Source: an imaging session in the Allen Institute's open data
# A resting visual cortex pauses when a pattern vanishes or jumps

In this mouse, the most widely shared response in visual cortex was a brief loss of activity. When a striped pattern vanished while she sat still, four in five neurons dimmed, across four depths and two areas, and then rebounded. The same thing happened when a pattern was repeated, which appears to make its stripes jump. A change of orientation largely prevented it, and so did walking.

The experiment was designed to find neurons that report a broken expectation. Two of its four kinds of surprise simply set off this collective pause. A third excited a group of cells that look like error detectors, although most of them lay in an area where one ordinary change of pattern worked just as well.

## The circuit and the experiment

The primary visual cortex (V1) receives signals from the eye by way of the thalamus and passes them to the neighbouring lateromedial area (LM), which sends feedback. Neurons in both prefer edges of particular orientations, and inhibitory neurons keep their summed activity in check.

The Allen Institute's OpenScope project imaged both areas for 74 minutes in a four-month-old female mouse, head-fixed on a wheel with no task. The calcium indicator jGCaMP8s was targeted to the cell bodies of excitatory and inhibitory neurons alike. The recording holds 1,148 cells in V1 and 910 in LM, at nominal depths of 60, 200, 325 and 405 µm, sampled 9.5 times a second. Activity is given as the percentage change in fluorescence (ΔF/F), an indirect measure of firing.

For 28 minutes the mouse watched full-screen drifting gratings in a fixed order: 90°, 45°, 0°, 45°, then a blank, each lasting 267 ms. In 140 of 1,248 rounds the third item was replaced by a blank, another 45°, a 90° or a field without stripes. Separate gratings in 14 directions were shown before and after. Later came a gapless stream of gratings in random order, gratings with irregular timing or motion, a synthetic film and small patches. This is the protocol's first session, so the sequence was presumably new to her.

The ordinary properties were in place. Eighty percent of cells distinguished between grating directions: 53% in the shallowest planes and 86% below. The mouse was fully still for 48% of the session and walked, at about 4 cm/s, for 21%.

## Both areas pause together when a grating ends

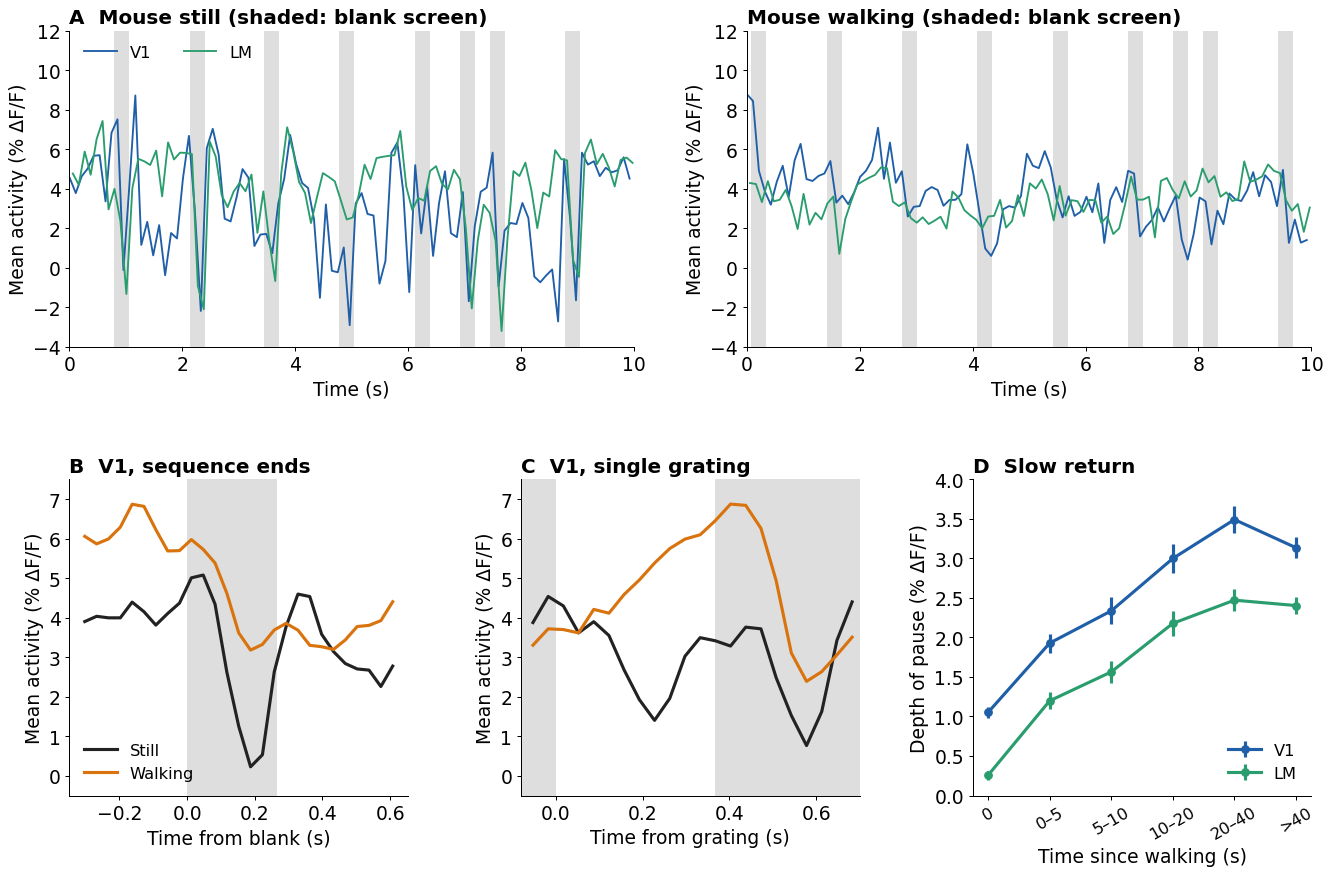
In the still mouse, the blank that closed each sequence took mean V1 activity from about 5% to almost zero (panels A and B). The trough came 190–210 ms after the grating ended in all eight planes. Activity was back by about 340 ms. Over 604 such blanks, 81% of cells dipped reliably and only 2% rose.

The depth of the pause, meaning how far the trough lies below the activity just before and after it, was 3.2% in V1 and 2.3% in LM. It was greatest in V1 at 325 µm (4.9%), near the layer that receives thalamic input, and smallest in the shallowest planes (1.4% in V1, 0.8% in LM), partly in step with each plane's overall signal size. The two areas shared each event. When V1 paused deeply so did LM, with a correlation of 0.69 across trials, against 0.12 between neighbouring trials. Yet the two imaged patches looked at points roughly 30° apart.

The pause is more than the fading of a visual response, since cells that did not prefer the departing grating dipped just as deeply. It is also unlikely to be optical. Cell bodies lost twice as much light as the tissue around them, and 57% of cells still dipped when all of that surrounding signal was discounted. Screen light would not depend on whether the mouse walked, and brain movement should be worse when she did.

The rebound coincided with the start of the next sequence, but it needs no new stimulus: it came at the same delay when a scheduled single grating was left out. When gratings came at irregular times it was less than half complete in V1 and barely present in LM, so a regular rhythm may contribute.

Electrical recordings in awake mice have shown that visual stimuli can trigger 3–5 Hz oscillations that make cortical neurons less responsive (Einstein and colleagues, 2017). Such rhythms have been tied to the loop between thalamus and cortex (Nestvogel and McCormick, 2022). The pause may be one cycle of that rhythm: a shared loss of thalamic drive, followed by a rebound burst. The thalamus was not recorded here, and the imaging is too slow to establish a frequency.

## Walking reverses the sign of V1's early response

During walking the pause shrank to 1.1% in V1 and 0.3% in LM. V1 activity still fell when a grating ended, but it stepped down with little rebound. The pause returned slowly once the mouse stopped (panel D). In V1 it measured 1.9% in the first five seconds, 3.0% after 10–20 seconds and 3.5% after 20–40 seconds. It therefore follows a state that outlasts the movement, probably arousal carried by acetylcholine or noradrenaline.

In the still mouse, a grating appearing on a blank screen also made V1 dip briefly (panel C). About 185 ms after onset, mean activity had fallen by 1.9%. During walking the same gratings raised it by 1.3%. The reversal held after long blanks too, so it is not just the tail of the previous rebound. LM showed almost no net change at rest and a rise of 1.1% during walking.

The message survived this. Tuned V1 cells still answered their preferred grating at rest, reaching 16% against 26% during walking. The V1 population identified which of 14 directions had been shown on 95% of held-out still trials and 98% of walking trials. Nor did a deep pause weaken the next response: cells preferring 90° reached 14.6% after the deepest pauses and 14.3% after the shallowest. At rest, a strongly driven minority evidently keeps firing while the background drops away.

## A repeat makes the cortex pause much as a blank does

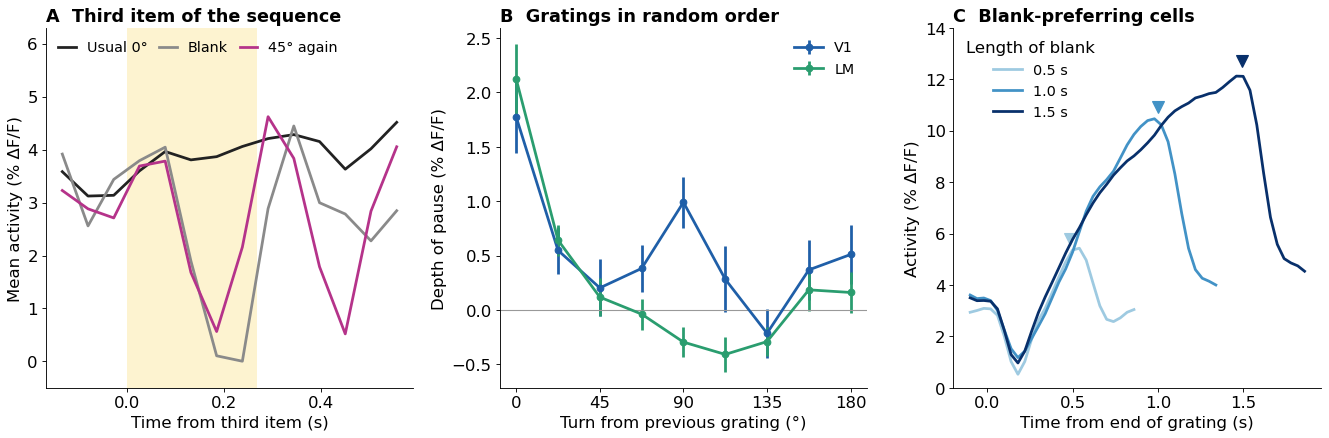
What a grating did to the resting cortex depended on the grating before it. In the random stream, a grating that repeated its predecessor produced a pause of 1.9% across both areas (35 trials). A turn of 22.5° produced 0.6%, and larger turns averaged 0.15% (354 trials). Panel B shows that the rule was cleanest in LM. V1 also paused moderately after right-angle turns.

Sameness alone was not the trigger. Each drifting grating appears to restart from its initial position, so a repeat makes the stripes jump by about half a cycle. When one blank followed another, or one motionless grating another, nothing changed on the screen and there was no pause (−0.3%, nine trials).

The effect of repeats predicts the response to one of the planned surprises. Replacing the third item with 45° puts three identical gratings in a row. The cortex paused at the first repeat (1.75%) and again at the second (1.4%), much as it did for repeats in the random stream, where no order could be expected (panel A).

The unexpected blank behaved like the expected one, with pauses of 3.1% and 2.8%. Blanks in the random stream gave a smaller pause, 1.8%, so context may matter somewhat. But in the first 350 ms, no cell answered the unexpected blank more strongly than it answered both the usual grating and the scheduled blank. The 159 cells tuned to the missing 0° grating did not fill it in. They reached 16% when it was shown and stayed at zero when it was withheld.

A plausible mechanism is a contest between excitation and inhibition. The jump of a repeat would recruit inhibition while addressing excitatory cells that have just adapted. A new orientation recruits fresh cells, which keep the network going. This is a guess, but it requires no prediction of the sequence.

## One cell in seven prefers the empty screen

After the pause, a large group of cells began to climb. These 307 cells, 15% of the total, were more active late in a one-second blank than during any of the 14 gratings, about half of them by a clear margin. They made up 21% of the two deeper planes and 10% of the upper two, and a quarter of V1 at 325 µm. The two most extreme, both in that plane, reached 100% and 114% during blanks, against 17% during gratings.

On separate trials with unpredictable gaps, the group rose from 1% at 0.2 seconds to 6% at half a second, 10% at one second and 12% at a second and a half (panel C, where triangles mark the next grating). The path was the same whatever the gap turned out to be. The next grating halved their activity within 200 ms, so the indicator is too quick to explain the slow climb.

Inhibitory VIP neurons in the upper layers are known to ramp up when an expected image is omitted (Garrett and colleagues, 2020). The cells here are probably too numerous and too deep to be mostly of that class. Their ramp needs no fixed rhythm, and may reflect gradual release from inhibition driven by the gratings. One result points the other way: the ramp was higher when a grating was missing from a regular series, reaching 18% at one second. Those trials came earlier in the session and followed more varied gratings, so expectation is only one possible cause.

## V1 cells that look like error detectors also answer an ordinary transition

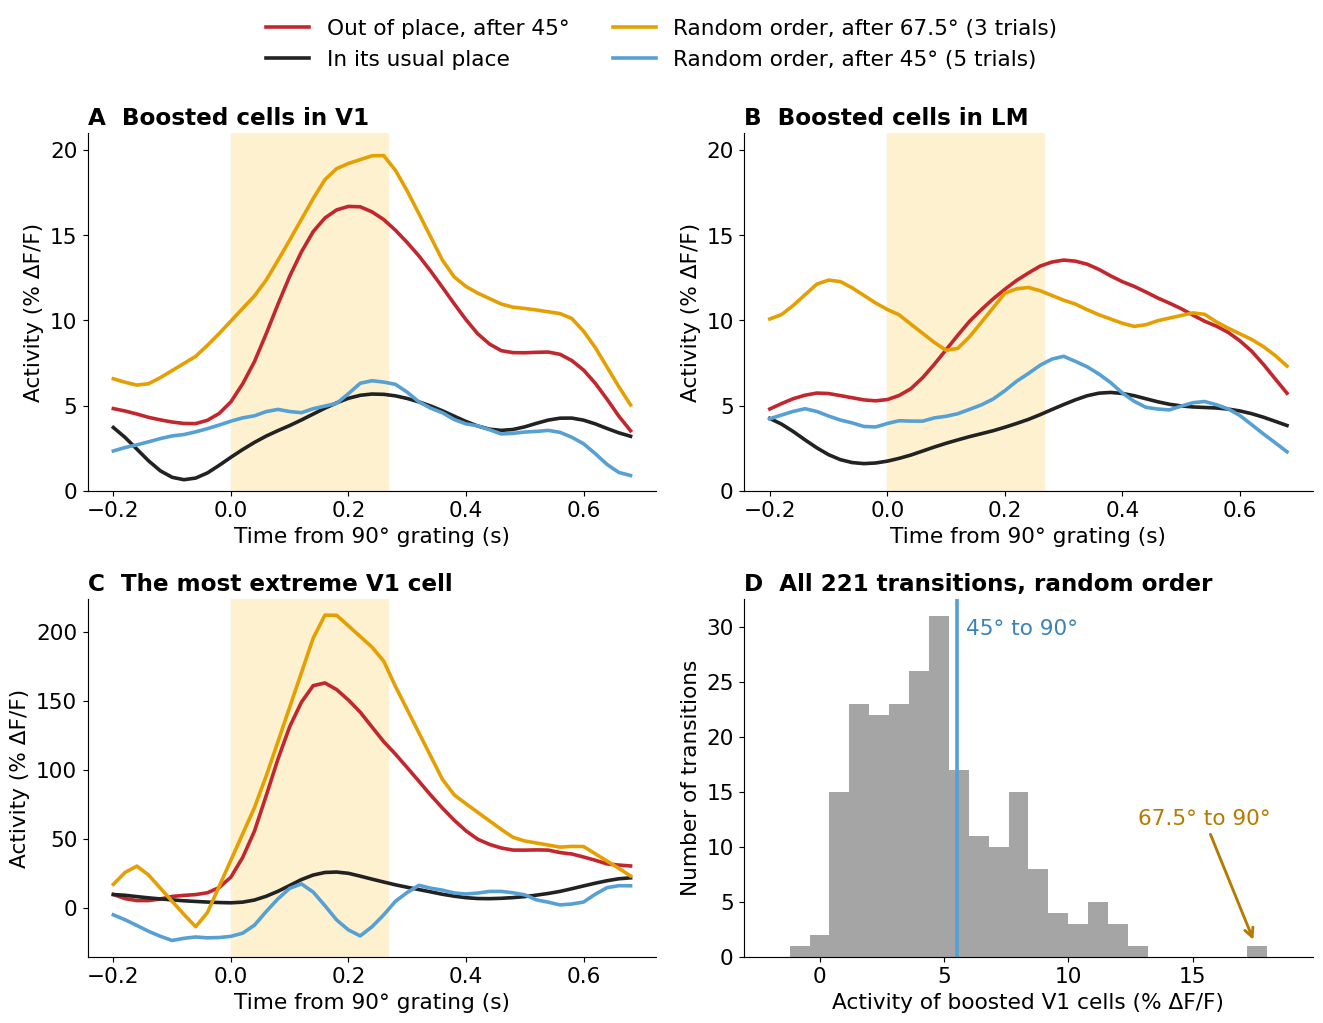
The misplaced 90° grating was the best candidate for a surprise signal. It drove 219 cells more strongly than either the usual third item or the same 90° grating in its usual first place. They were 14% of V1 and 6% of LM, where chance would give at most one cell. On held-out trials, 150–350 ms after onset, they averaged 15% in V1 and 12% in LM (panels A and B). The same grating gave about 5% in its usual place, where it follows the blank and its pause, and about 8% in the random stream. The boost was similar during stillness and walking, showed no trend over 34 occurrences and was not followed by a change in walking speed.

It was also fast, reaching half its size after 80–100 ms in V1 and 120–180 ms in LM. That order argues against a signal handed down from LM, although the two patches viewed different parts of the screen.

The random stream then offered a test. Among 221 transitions that occurred at least three times, one stood apart: 67.5° followed by 90° (panel D). It took the boosted V1 cells from 8% to 18%, nearly as large a rise as the surprise gave. The most extreme cell, at 200 µm in V1, gave 123% to the misplaced grating, 19% to the same grating in its usual place and 166% to this unremarkable transition (panel C). A broken rule is therefore not necessary to drive the V1 group. The LM group was already active during the 67.5° grating and rose no further.

The simplest sensory account fails too. The exact transition that formed the surprise, 45° to 90°, gave only about 6% in the random stream, and 1% in the extreme cell. These comparisons rest on just three and five trials. My guess is that the cells need priming by a nearby orientation. A 67.5° grating would supply it directly, and the sequence would supply it through the 90° and 45° gratings of the preceding half second. But 112.5°, equally near, did not prime the extreme cell in two trials, and the random stream never contained the full run of 90°, 45°, 90°. A true contribution from expectation remains possible.

In mice trained in a virtual corridor, unexpected stimuli amplify the V1 cells most selective for them (Furutachi and colleagues, 2024). The match here is partial. Only 41 of the 151 cells selective for 90° belonged to the boosted group. As a whole, those selective cells answered the misplaced grating and the randomly ordered one alike (17.5% and 17.0%).

The stripe-free substitute recruited a largely different set of 99 cells, concentrated in the deepest LM plane, where they were 15% of the population. Only 13 overlapped with the boosted group. That stimulus probably changed the brightness of the whole screen and had no matched control, so these may simply be cells that respond to brightness.

## V1's response to the most-shown orientation grew, but only at rest

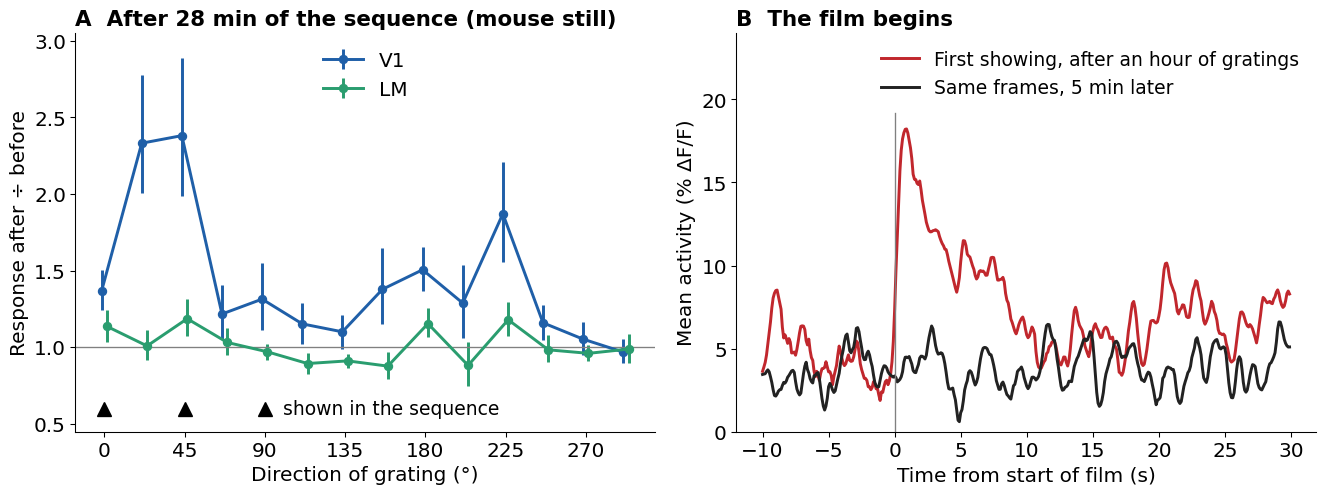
Long repetition wore down few responses. Cells tuned to 0° held at 15–16% from the first quarter of the sequence block to the last, the same level they reached in the random stream. The exception was LM cells tuned to 45°, which lost about a quarter of their response.

More unexpectedly, that same orientation gained strength in V1. The sequence contained about 2,500 gratings at 45°. Afterwards, in the still mouse, V1 cells tuned to that orientation answered single gratings 2.1 times as strongly as before (95% interval 1.6–2.7), and LM cells only 1.2 times (panel A). Among cells that were already tuned beforehand, the gain was 1.7 in V1 and absent in LM.

V1's gain extended to two directions that the sequence never contained: the neighbouring 22.5°, and 225°, the same stripes moving the opposite way. Roughly perpendicular stripes changed little, by factors of 1.06 in V1 and 0.90 in LM. The focal plane drifted by 8–13 µm over the session, but that would hardly favour one range of orientations.

This could be rapid strengthening of the most-used inputs, but three observations counsel caution. The gain was absent during walking (1.0 in V1, with only six walking trials beforehand). No comparable growth appeared within the sequence itself. And the mouse's early rests were longer and probably drowsier, although V1's gain persisted when long rests were left out.

The most that can be said is that V1's responses near 45° were initially weak at rest and later were not. Exposure may have made them more resistant to the resting state's suppression. A shift in gaze or eyelid position cannot be excluded.

## The start of a film outdoes every planned surprise

The largest surge of neural activity in the session came when the film began, after nearly an hour of gratings (panel B). Mean activity rose from 4% to 16% over the first two seconds and took about ten seconds to subside. When the film looped five minutes later, the same frames produced 4%. The mouse did stir, but the rise began before the wheel moved, and ordinary starts of walking took the population to about 9% at most. The session's very first gratings, during which she also walked, gave 10%. Not every new image had this effect: the switch from film to small patches lowered activity.

The shallowest LM cells changed most strikingly. They had been the least tuned to gratings (40%) and had averaged 1.5% activity. At the start of the film they reached 14%. Their earlier quiet did not reflect an inability to respond.

The resting cortex was also calmer during the film. At matched times after walking, rapid shared fluctuations in V1 were little more than half their size during the sequence. They stayed small during the later mapping with small patches. The pausing regime may thus be a product of large, uniform patterns seen at rest, although the fluctuations had begun to shrink before the film and the mouse fidgeted more late in the session.

The film's surge happened once, and probably combines fresh, unadapted inputs with a jolt of arousal. It fits the rest of this one session in one mouse. At this early stage of exposure, how V1 and LM answered an image depended strongly on the animal's state and on what had just been seen. Evidence that they had learned the order of the sequence was slight, and rests mainly on the misplaced grating.

